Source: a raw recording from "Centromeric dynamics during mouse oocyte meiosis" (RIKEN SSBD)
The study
Confocal time-lapses of mouse oocytes in meiosis, on SUMO, PIAS ligases, Sgo2 and PP2A at centromeres, and on centromeric cohesion. This oocyte expresses mEGFP-Rec8f(nc)-mCherry-CENP-C: two tags at kinetochores joined by what is, by its name, a non-cleavable Rec8 fragment. Rec8 is the meiotic cohesin subunit cut by separase.

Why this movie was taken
It is one of several recordings with this fusion, alongside others with a cleavable fragment; it probably serves as the control for a cleavage reporter (inferred from the names). It was not chosen for what it shows. Left: fluorescence, mEGFP green and mCherry magenta, probably both on the fusion (overlap looks white); maximum projection of only 5 planes 3.9 µm apart, so signal between planes can be missed. Right: transmitted light, middle plane. Field 35 µm, 0.138 µm per pixel; 270 frames about 2.01 min apart, 0 to 539.9 min; one frame is missing and black. The starting stage is not recorded, and no treatment is stated. Whole-field jumps are probably re-centring. Smoothed, gamma 0.8, fixed contrast per channel; bleaching is uncorrected.

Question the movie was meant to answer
How do the positions and the relative green and magenta signals of the kinetochore fusion behave over the recording?

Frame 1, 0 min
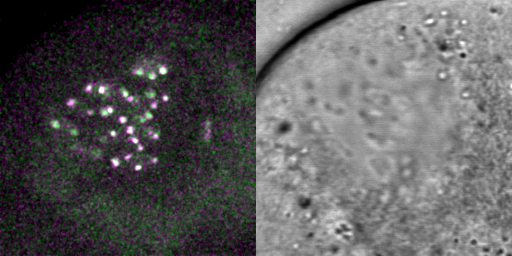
The system is the chromosome-segregation machinery of a mouse oocyte in meiosis. Its 20 bivalents are homologous pairs held together by Rec8 cohesin on their arms; each homologue's two sister kinetochores normally act as one unit, pulled toward one spindle pole. At anaphase I, separase cuts arm Rec8 and homologues part, while Sgo2-PP2A protects centromeric Rec8 until meiosis II. Here CENP-C anchors the fusion at kinetochores. In a cleavable version, separase would release the mEGFP-bearing piece and leave mCherry behind; this fragment, non-cleavable by name, should keep both tags together, so loss of mEGFP alone would need another explanation.

The oocyte has probably already broken down its nuclear envelope and is in prometaphase or metaphase I: no nuclear rim or nucleolus shows, and about 30 kinetochore foci, of 40 expected, are spread over roughly 15 µm. No plate is seen edge-on, but a plate viewed along a steeply tilted spindle would also look scattered, so one frame cannot separate the two stages. The foci sit in a smooth, granule-poor zone near the cortex, probably the spindle excluding organelles, though no microtubules are labelled. Most foci carry both mEGFP and mCherry, as an intact fusion would. Some lean toward one tag, which noise or slight channel offset could produce. A faint elongated signal apart from the group is unidentified.

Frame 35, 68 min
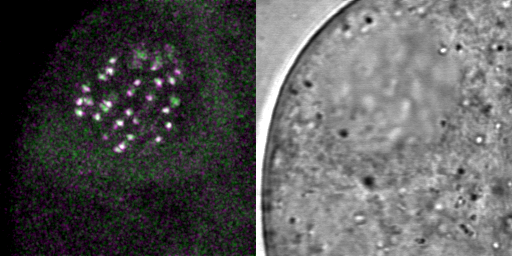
The oocyte keeps its homologues joined, and many of its bivalents probably already sit bi-oriented along one spindle axis. About 30 kinetochore foci spread over roughly 14 µm, and close pairs about 2 µm apart keep recurring in one shared direction, more often than random orientations would give. That direction turns gradually, by roughly 50° over the hour, so much of the apparent rearrangement is probably a whole spindle turning, not bivalents shuffling independently. The short paired distance fits a spindle tilted steeply in depth, which would show its chromosomes as a disc and hide any plate; the exact stage, prometaphase or metaphase I, stays open. Chromosome-like bodies show inside the persistent granule-poor zone.

The outlying elongated signal lies along the same axis, about 9 µm from the centre of the group at first. It swings round with the axis as it comes to the group's edge by 46–56 min. It is therefore probably something near one spindle pole; a late-congressing bivalent is less likely.

Most foci retain both mEGFP and mCherry, so the fusion appears intact. That does not yet test resistance to cleavage, since separase is normally inhibited by securin and CDK1–cyclin B until anaphase [PMC12017502]. Foci that dim in both tags and recover probably pass between planes.

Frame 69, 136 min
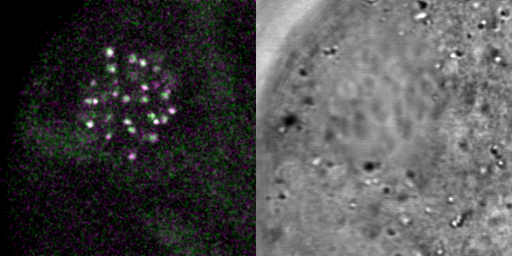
The oocyte still holds its homologues together on what is probably one slowly turning spindle. Over these 68 minutes its kinetochores stay within a region about 12 by 14 µm, with no plate edge-on and no lasting split into two sets. Close pairs about 2 µm apart still share one direction, which turns by roughly a further 40°, as expected of bi-oriented bivalents on a spindle tilted in depth. This makes independent shuffling on unstable attachments the weaker reading. The kinetochores briefly gather toward opposite sides at 102 and 124 min, but this is gone by 136 min, so it is not anaphase. Some bodies in the granule-poor zone look ring-like, as bivalents with two crossovers can, although defocus could give the same look.

The faint elongated signal stands clear of the group again from about 106 min, at the end of the group that the shared axis points to. It did not congress, so a structure near a spindle pole remains the better guess.

Slightly fewer foci are distinct at 136 min, about 25, and several are blurred. The cortex also goes out of focus, so the sampled depth has probably shifted and kinetochores lie between planes, rather than having lost the fusion.

Most distinct foci still carry both mEGFP and mCherry, with no consistent loss of mEGFP. This fits an intact linker, but with homologues still together, it says nothing yet about resistance to separase.

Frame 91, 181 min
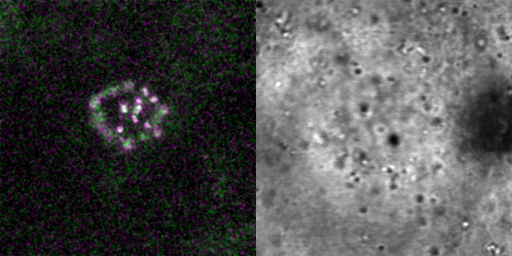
The oocyte enters anaphase I between 161 and 163 min: its kinetochores split into two sets. At 161 min they still form one group of about 30 foci over 13–15 µm. Two minutes later most are gathered on one side while about five trail some 12 µm away, and at 165 min a compact set of about 15 and a curved row of five stand roughly 15 µm apart. They part along the direction that close kinetochore pairs shared just before, so homologues are being pulled apart along a spindle axis already set. The oocyte's surface folds inward beside the sets at 165 min and a deep cleft shows at 167 min, most likely the polar-body furrow.

The smaller row leaves the sampled planes by 167 min. The set that stays in view tightens to 11 µm or less, then by 181 min forms a roughly 10 µm ring with central foci. About 20 foci are distinct, as expected for one set of homologues whose sister kinetochores remain paired.

Separase must therefore have become active and cut arm Rec8. Foci in both sets still carry mEGFP and mCherry, and their ratio through 171 min is no lower than in the minutes before, though a few inner foci lean toward mCherry. This is the first real test of the linker here, and it appears uncut.

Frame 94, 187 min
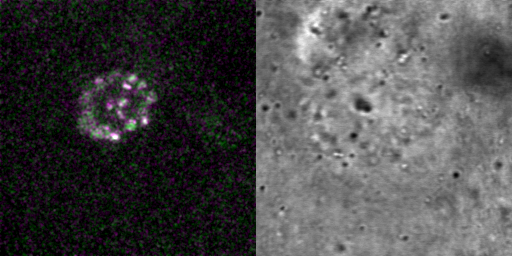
The oocyte keeps one separated set of homologues in the same ring with a few central foci, about 10–11 µm across. The set neither tightens nor splits over these six minutes, so the fast poleward gathering of anaphase I is over. The ring drifts only about 2 µm while a shadow beside it shifts about 9 µm and the granules in view change. The cell is probably rolling or streaming around a comparatively steady chromosome set, and because the ring survives this, it is probably a real arrangement rather than a momentary effect of focus.

The other homologue set is not resolved. A faint haze about 13 µm away, barely above noise, could be that set out of focus or just cytoplasm.

Central foci still lean toward mCherry, while the blurred rim keeps both tags. No progressive mEGFP loss follows, as an uncut linker would predict after separase has acted.

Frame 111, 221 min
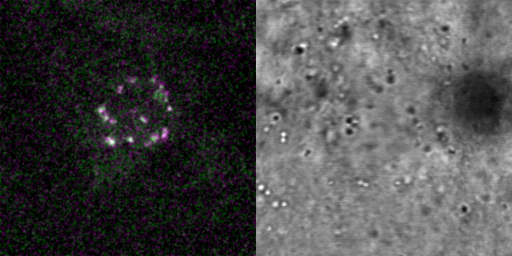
The oocyte keeps its set of homologues in a ring about 10 µm across for another 34 minutes while individual kinetochores go on moving inside it. Inner foci shift between 193 and 205 min, line up briefly at 209 min, then largely leave the centre in view, so that at 221 min one or two remain inside a sparse rim. The set is probably in the interval between the two divisions, with sister pairs beginning to move on a reorganising spindle as meiosis II approaches. Another oocyte with the same fusion also keeps a compact, partly ring-like set for about an hour after anaphase I. No second set or polar body is in view.

About 15 distinct foci remain, and both tags are dimmer at 221 min, so some kinetochores probably lie between planes; bleaching may contribute. Foci leaning toward mCherry now occur on the rim, among others with both tags, and the overall mEGFP to mCherry balance is unchanged from just after anaphase I. The linker therefore still appears uncut after separase activity.

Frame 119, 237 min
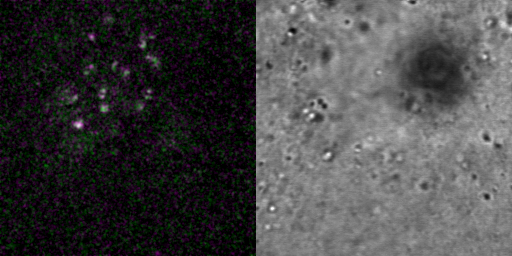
The oocyte's ring of kinetochores opens between 231 and 237 min, about 70 min after anaphase I, into an irregular array about 9 by 14 µm. The sister pairs are probably spreading as a meiosis II spindle assembles, although a tilt of the ring could contribute. A sibling oocyte with the same fusion opens its set in a similar way after anaphase I. No plate forms yet.

The kinetochores dim to about five weak foci at 235 min, but about 15 are back two minutes later. The round, dark body beside them, about 10 µm wide, comes into sharp focus at the dim moment, so the sampled depth probably shifted. Both tags fade and return together, ruling out lasting mEGFP loss in those foci. That body carries no tagged kinetochores and is unidentified; an oil droplet from microinjection is one guess.

At 223 min a few bright double-tagged foci appear about 23 µm from the ring, and one or two remain faintly at 225 min. They are most likely the other homologue set, on its way to or already in the first polar body.

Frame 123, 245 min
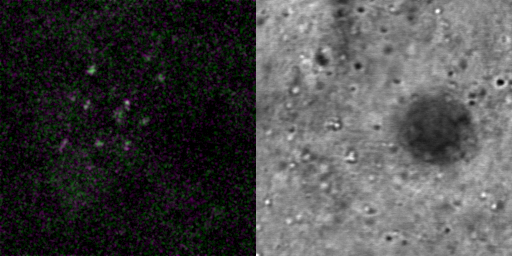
The oocyte's retained kinetochores stay in an open array, neither gathering into a plate nor separating further, most consistent with meiosis II spindle assembly after anaphase I. About 10 distinct foci span roughly 12–13 µm, fewer than at 237 min, and a haze persists at the array's edge. Two faint foci appear in that area at 243 min, so the haze probably comes partly from kinetochores lying between or beyond the sampled planes. The array may therefore extend to about 16 µm, and the dimming need not mean lost fusion.

The dark body slides about 5 µm past the kinetochores, mostly before 241 min, so it is not fixed to the spindle and probably lies at another depth. A dark groove-like line now beside the array could be a cortical fold or the boundary with the polar body, but no body beyond it is clear yet.

Foci lean toward mCherry at 241 min, while by 245 min several show stronger mEGFP. This two-way fluctuation fits noise or focus better than progressive cleavage.

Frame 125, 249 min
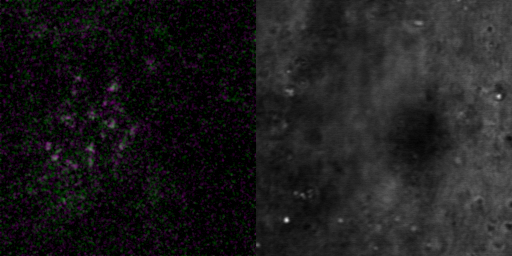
The oocyte's retained set still forms one irregular array about 12–13 µm across, with no plate, so the sister pairs are probably still being gathered onto a forming meiosis II spindle. Only about six weak foci are distinct at 247 min, but 15 or more appear two minutes later. Kinetochores cannot plausibly lose and rebuild the fusion that fast, so the sampled planes have probably moved off the chromosomes and then back through more of them. The dark body and granules blur at the same time and the groove-like line is no longer distinct, which supports a change in depth; the darker transmitted light is not itself a cell response.

The haze at the array's edge persists, so more kinetochores may still lie out of focus there.

Many foci carry both tags, although several now lean toward mCherry, reversing the mEGFP lean of 245 min. At this low signal, that swing again fits noise or focus better than cleavage.

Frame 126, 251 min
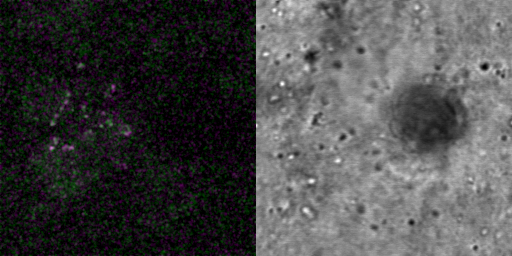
The oocyte's retained kinetochores still form one loose array about 11 by 12 µm, with no plate, as expected while a meiosis II spindle is still assembling. About a dozen weak foci are distinct, down from 15 or more two minutes ago. Several chromosomes probably left the sampled planes again, because granules and the dark body, now showing internal folds, sharpen at the same moment. Granules in focus also cover the array's area, so the transmitted plane probably lies outside the granule-poor spindle zone. A short row of foci along one edge is too brief and incomplete to call alignment.

Some foci carry both tags and others lean toward mCherry, as at 249 min, so no progressive mEGFP loss is shown. The haze at the array's edge, however, looks mainly mEGFP. Out-of-focus intact fusion should carry both tags, so my reading of it as hidden kinetochores weakens; cytoplasmic mEGFP or autofluorescence may contribute. At this signal level, it is not evidence that separase has released a fragment.

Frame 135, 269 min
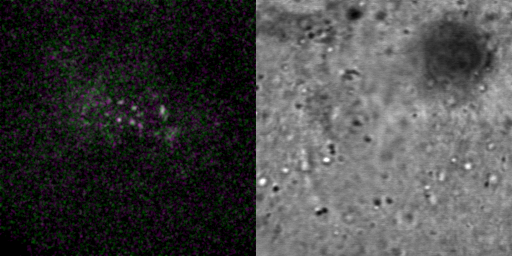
The oocyte has completed the first division: a smooth, rounded body bulges beside the granule-poor zone at 253–255, 261–263 and 267 min, across a deep groove, and at 261 min it shows several bright kinetochores. It is most likely the first polar body holding the other set of homologues. These kinetochores lie about 25 µm from the oocyte's array, close to the distance of the foci seen at 223 min. A neighbouring oocyte is less likely because no zona shows between them.

This is the expected product of the anaphase I seen at 163–165 min. By 269 min the polar body is almost out of the field, because the whole view shifts by about 6–7 µm, not because the body disappears.

The oocyte's own set, about 20 foci at 261 min, is probably assembling on a meiosis II spindle. At 269 min about ten form a narrower band, but hidden kinetochores prevent calling it a plate.

Foci in both sets still carry mEGFP and mCherry, so the linker resisted the separase activity that parted the homologues, as its name predicts. Sgo2-PP2A protection near centromeres could in principle also contribute.

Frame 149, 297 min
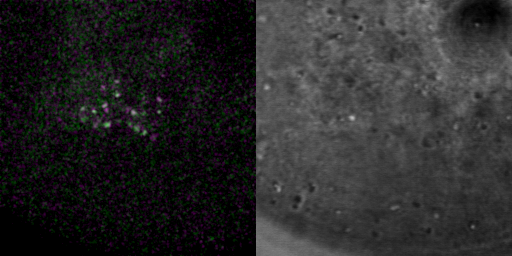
The oocyte's own chromosome set is most likely in early meiosis II, still arranging itself rather than segregating. The narrow band at 269 min did not last, so it was not a settled plate: the kinetochores open into an irregular arc about 11 by 8 µm. They gather loosely toward two sides at 273 and 283 min, bridge the gap at 287 min, and show a gap of about 2 µm again at 293–297 min. It never widens progressively, so this is not anaphase II; an oblique, partly sampled ring could look the same. Mouse oocytes normally hold at metaphase II until fertilisation [PMC1794241], so none is expected. The polar body now lies outside the field.

A granule-poor zone extends from the kinetochores toward the cortex at 279–293 min, probably where the spindle excludes organelles.

At least 20 foci are distinct at 293 min, and most carry both mEGFP and mCherry. The lean fluctuates, so the fusion appears intact. The diffuse haze ends at the oocyte's margin, favouring cytoplasmic mEGFP or autofluorescence over hidden kinetochores.

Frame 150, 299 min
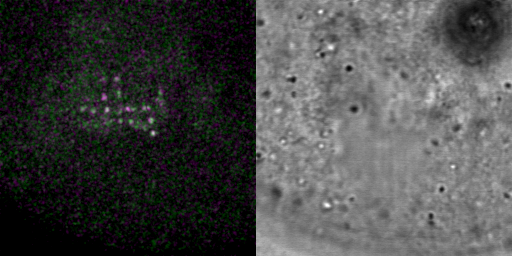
The oocyte's kinetochores still belong to one set. The roughly 2 µm gap seen at 293–297 min now contains several foci, which fits the earlier view that it was not anaphase II. About 15–20 foci span roughly 11 by 7 µm, many in a loose row about 9 µm long with others on both sides. This could be sister pairs beginning to align for metaphase II, but one frame cannot establish a plate. Granules and the dark body sharpen at the same time, so a change in sampled depth could have filled the gap without chromosome movement.

The granule-poor zone is clear again, about 13 µm wide and extending from the kinetochores toward the cortex. It is probably part of the spindle seen obliquely; faint streaks running cortexward might be its fibres, but without a microtubule marker that is a guess.

Several foci now lean toward mCherry while neighbours keep both tags, the same mixed fluctuation as before and not progressive mEGFP loss.

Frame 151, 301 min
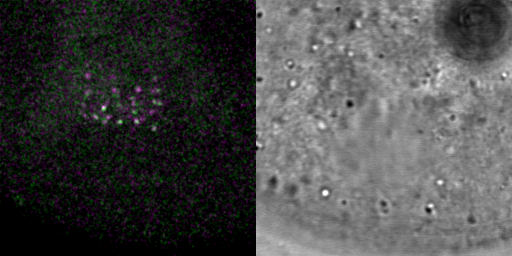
The oocyte still holds one loose set of kinetochores, and the row that suggested alignment at 299 min does not persist: two minutes later about 20 foci spread over roughly 11 by 7 µm with no plate. Some lie loosely along the edges nearer to and farther from the cortex, but others fill the roughly 4 µm between, so this is not segregation. Granules change at the same time, so a different sampled depth could account for much of the rearrangement.

Darker, elongated bodies now lie among the kinetochores at the inner end of the granule-poor zone, pointing roughly cortexward. They are probably chromosomes, perhaps stretched along a spindle directed toward the cortex, so my guess that the streaks were spindle fibres weakens. After the first division they should be sister pairs, but they cannot be resolved individually.

Foci farther from the cortex lean toward mCherry, while several nearer it carry both tags. One frame of this pattern does not show mEGFP loss; depth or channel offset could produce it.

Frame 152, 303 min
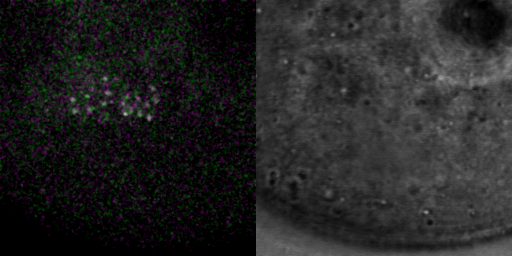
The oocyte's kinetochores remain one set, still without a plate. About 20 foci span roughly 12 by 5.5 µm along the cortex-facing side, now in two loose groups with a gap of about 2 µm between them. The gap is no wider than at 293–297 min and was occupied at 299–301 min, so the groups are not moving steadily apart as in anaphase. An uneven ring or belt, sampled at changing depths, probably explains it better. The oocyte's margin sharpens while the granule-poor zone and the elongated bodies fade, so the depth in view has probably changed again. Losing sight of those bodies therefore says nothing about the chromosomes, and their identity stays a guess.

The mCherry lean in foci farther from the cortex does not last: several there now carry both tags, and a few elsewhere lean toward mEGFP. Because kinetochores would not readily regain a cleaved mEGFP piece in two minutes, depth or noise is the likelier cause. The linker appears intact.

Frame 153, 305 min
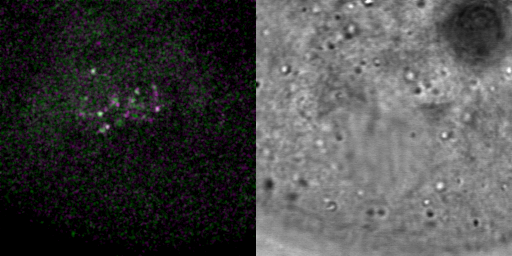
The oocyte's kinetochores still belong to one set, and the roughly 2 µm gap at 303 min is occupied again, so the two groups were not separating sister chromatids. About 15 foci span roughly 11 µm along the cortex-facing side, without a plate. One double-tagged focus sits nearly 4 µm from its closest neighbour, away from the cortex. It could be an uncongressed chromosome, but one frame is not enough to say so.

The granule-poor zone reappears as granules sharpen, so the sampled depth has probably changed again. Long, faint streaks run cortexward about 6 µm beyond the kinetochores. That reach revives spindle fibres as a guess for the streaks, while the shorter, darker bodies among the kinetochores still look more like chromosomes. A tilted spindle could place its other half out of view.

Several foci at one end of the set lean toward mCherry, while others keep both tags. This mixture again shows no progressive mEGFP loss.

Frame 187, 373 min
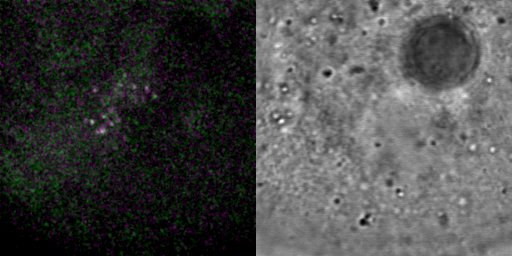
The oocyte keeps its kinetochores in one set through these 68 minutes, and the set gradually turns. At 305–317 min its long axis lies roughly along the cortex; by 361–373 min it is tilted 20–30° further, and its length falls from about 11 to 9–10 µm. The granule-poor zone still borders its cortex-facing side, so the spindle has probably turned as a whole, although the oocyte itself may have rolled.

At 373 min about 15 foci form two loose groups, with a gap of roughly 2 µm. Similar gaps have closed before, and the set is not lengthening, so this is not anaphase. The lone focus at 305 min cannot be followed, leaving congression untested.

The dark body resolves at 351 min into a smooth, refractile sphere that excludes the mEGFP haze, strengthening the oil-droplet guess.

Only about seven foci show at 351 min, but more return by 361 min, so depth explains that loss. Both tags persist, dimmer, perhaps from bleaching; selective mEGFP loss is not evident.

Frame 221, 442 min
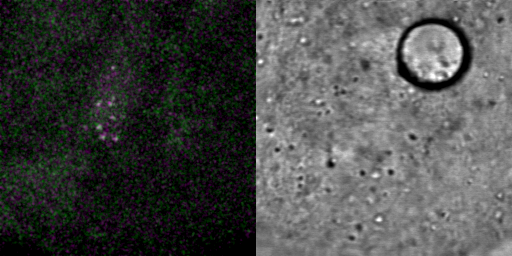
The oocyte keeps its kinetochores in one set, which continues to turn and narrows. Its long axis was oblique to the cortex at 373 min; it steepens in two steps, by roughly 20–30° soon after 375 min and again between about 415 and 430 min, and stands nearly perpendicular by 442 min. The oocyte's margin hardly turns with it, so the spindle has probably rotated within the cell, although tilt in depth could contribute. The gap seen at 373 min does not widen, so anaphase has not begun.

About 20 foci span 8–9 µm each way at 395 min, whereas about 10 form a band roughly 4 by 10 µm at 442 min. Chromosomes may be aligning into a plate seen edge-on, but the refractile sphere's changing outline shows a shift in depth, and only about seven foci show at 419 min. Hidden kinetochores could therefore account for much of the narrowing.

Several foci lean toward mEGFP at 395 min and toward mCherry later, but most of the brighter ones at 442 min carry both. Selective mEGFP loss is still not evident.

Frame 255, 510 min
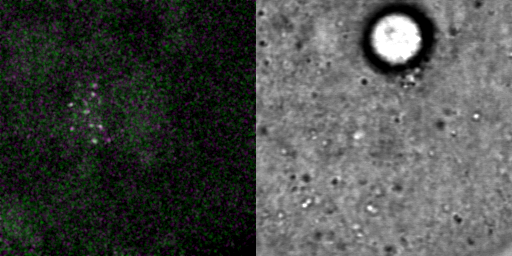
The oocyte keeps its kinetochores in one set, and its spindle turns a little further rather than entering anaphase. The array still stands across the cortex, and by about 490 min it has leaned roughly another 20° past its direction at 442 min. At 464–476 and 498 min the granule-poor zone, which earlier lay on its cortex-facing side, lies to one flank, running roughly parallel to the cortex. Chromosomes and surrounding cytoplasm having turned together favours whole-spindle rotation over chromosome reshuffling. It also brings the spindle toward the usual arrangement of metaphase II mouse oocytes, which hold it parallel to the cortex [PMC8448345].

The narrow band at 442 min now looks like partial sampling, not plate formation: about 20 foci spread over roughly 10 by 6–8 µm at 464–476 min. A gap of about 3 µm across the array at 464 min is partly filled by 476 min, and the array never lengthens, so sister chromatids are not parting. By 510 min about ten foci span 5 by 8 µm, but the sphere defocuses strongly, so kinetochores are probably hidden again.

Most foci still carry both mEGFP and mCherry, with scattered leans either way. Selective mEGFP loss is not evident.

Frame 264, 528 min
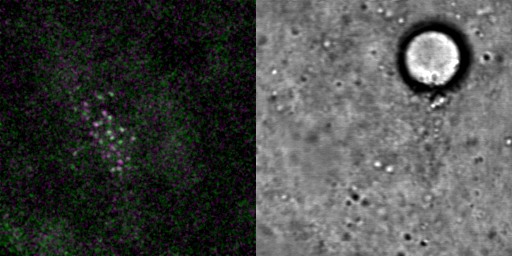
The oocyte still holds its kinetochores in one set, which may now be aligning, though a plate is not established. Just four minutes after the sparse view at 510 min, the array is again 10–11 µm long. About 20–25 foci are distinct at 526–528 min, supporting the view that the missing kinetochores were only out of the sampled planes. The set narrows from about 6–7 µm at 522 min to 4–5 µm at 528 min. Unlike the band at 442 min, this one includes many foci, so undersampling explains it less well, but a plate or tilted belt seen edge-on would look alike.

A gap across the array at 518 min fills by 522 min, so anaphase II has not begun. The granule-poor zone still flanks the kinetochores at 518 min, and the array shows no further steady turning, consistent with the spindle having settled.

Most foci carry both mEGFP and mCherry, with scattered leans either way, so the linker that came through anaphase I uncut still appears intact.

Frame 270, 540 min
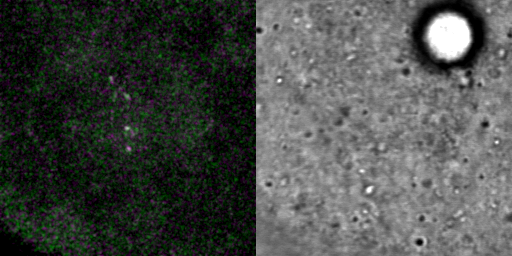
The oocyte ends the recording with its kinetochores still in one set and no stable plate. The narrowing at 528 min does not last: by 534–536 min about 15–20 foci spread over 9–11 by 7–8 µm, so my suggestion that chromosomes were aligning now looks premature. A gap of about 2–3 µm across the array at 530 min is filled by 532 min, so it was not anaphase II. Holding in meiosis II without dividing is what an unfertilised mouse oocyte normally does.

Only four or five foci remain at 540 min, along a line nearly 10 µm long and with a wider gap. The refractile sphere defocuses as they fade from 538 min, so most kinetochores have probably left the sampled planes again. The array's length is unchanged, giving no sign that sets are parting.

Foci still carry both tags or lean either way, even after nine hours of dimming, so selective mEGFP loss is never established. Because homologues did part at 163–165 min, this fits a linker that resisted separase at anaphase I.

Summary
In mouse meiosis I, Rec8 cohesin holds homologues together until separase cuts it along chromosome arms, while Sgo2-PP2A protects centromeric Rec8 so that sister kinetochores stay paired. CENP-C anchors the fusion at kinetochores.

From 0 to 161 min about 30 of 40 expected kinetochores spread over 13–15 µm beside the cortex. Close pairs share one direction that slowly turns, so bivalents are probably already bi-oriented on a spindle tilted in depth. Anaphase I follows at 161–163 min: at 165 min two sets stand roughly 15 µm apart along that axis, and a furrow cuts in by 167 min. One set stays in view as a roughly 10 µm ring (181–231 min); the other reappears at 223 and 253–263 min, in the latter period within a rounded first polar body.

The retained ring opens at 231–237 min and persists as one set without a lasting plate, probably in meiosis II. It turns from roughly parallel to the cortex (305 min) to nearly perpendicular (442 min) and about 20° further by 490 min. Gaps repeatedly close, so no anaphase II is seen by 540 min.

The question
Largely answered. Kinetochores go from one broad group (0–161 min) to two parting sets (163–165 min), then a ring (181–231 min) and one irregular, turning array (237–540 min). Most distinct foci carry both tags throughout. On display-scaled intensities the mean mEGFP to mCherry ratio is about 0.94 just before anaphase I, 0.99 during it and 0.98 over the next 50 min, and stays at about 0.9–1.0 later. An oocyte with the cleavable fragment falls from about 1.0 to 0.6 after its anaphase I, whereas one with that fragment that stays in meiosis I keeps a ratio near 1, and a second non-cleavable oocyte does not change. The linker therefore resists separase here, and its position at the centromere alone does not explain this, because the cleavable version is not spared there. Leans of single foci come and go with noise and depth. Low late signal, some saturated early foci and few oocytes limit precision.

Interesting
1. Before anaphase, paired kinetochores already share an axis, which turns by more than 100° in projection over about 150 min and predicts the direction of homologue separation. Spindle rotation is fairly likely, though rolling of the oocyte could contribute. A faint elongated signal near one end of this axis turns with it and may mark a spindle pole; pole and microtubule labels would test both.

2. The retained set stays a ring for about 50 min after anaphase I and then opens, as in a sibling oocyte. It probably reflects the change from the first to the second spindle. I am confident of the order but not of the mechanism. Labelled microtubules and full-depth sampling would show it.

3. The meiosis II array turns between about 305 and 490 min, while the oocyte's margin hardly turns between 373 and 434 min and the granule-poor zone comes to lie on its flank. Whole-spindle rotation toward the usual orientation parallel to the cortex is fairly likely, though tilt could contribute. Three-dimensional tracking of spindle poles would test it, and actin inhibition could probe the mechanism. Lack of a clear plate may be only hidden kinetochores; denser sampling would tell.

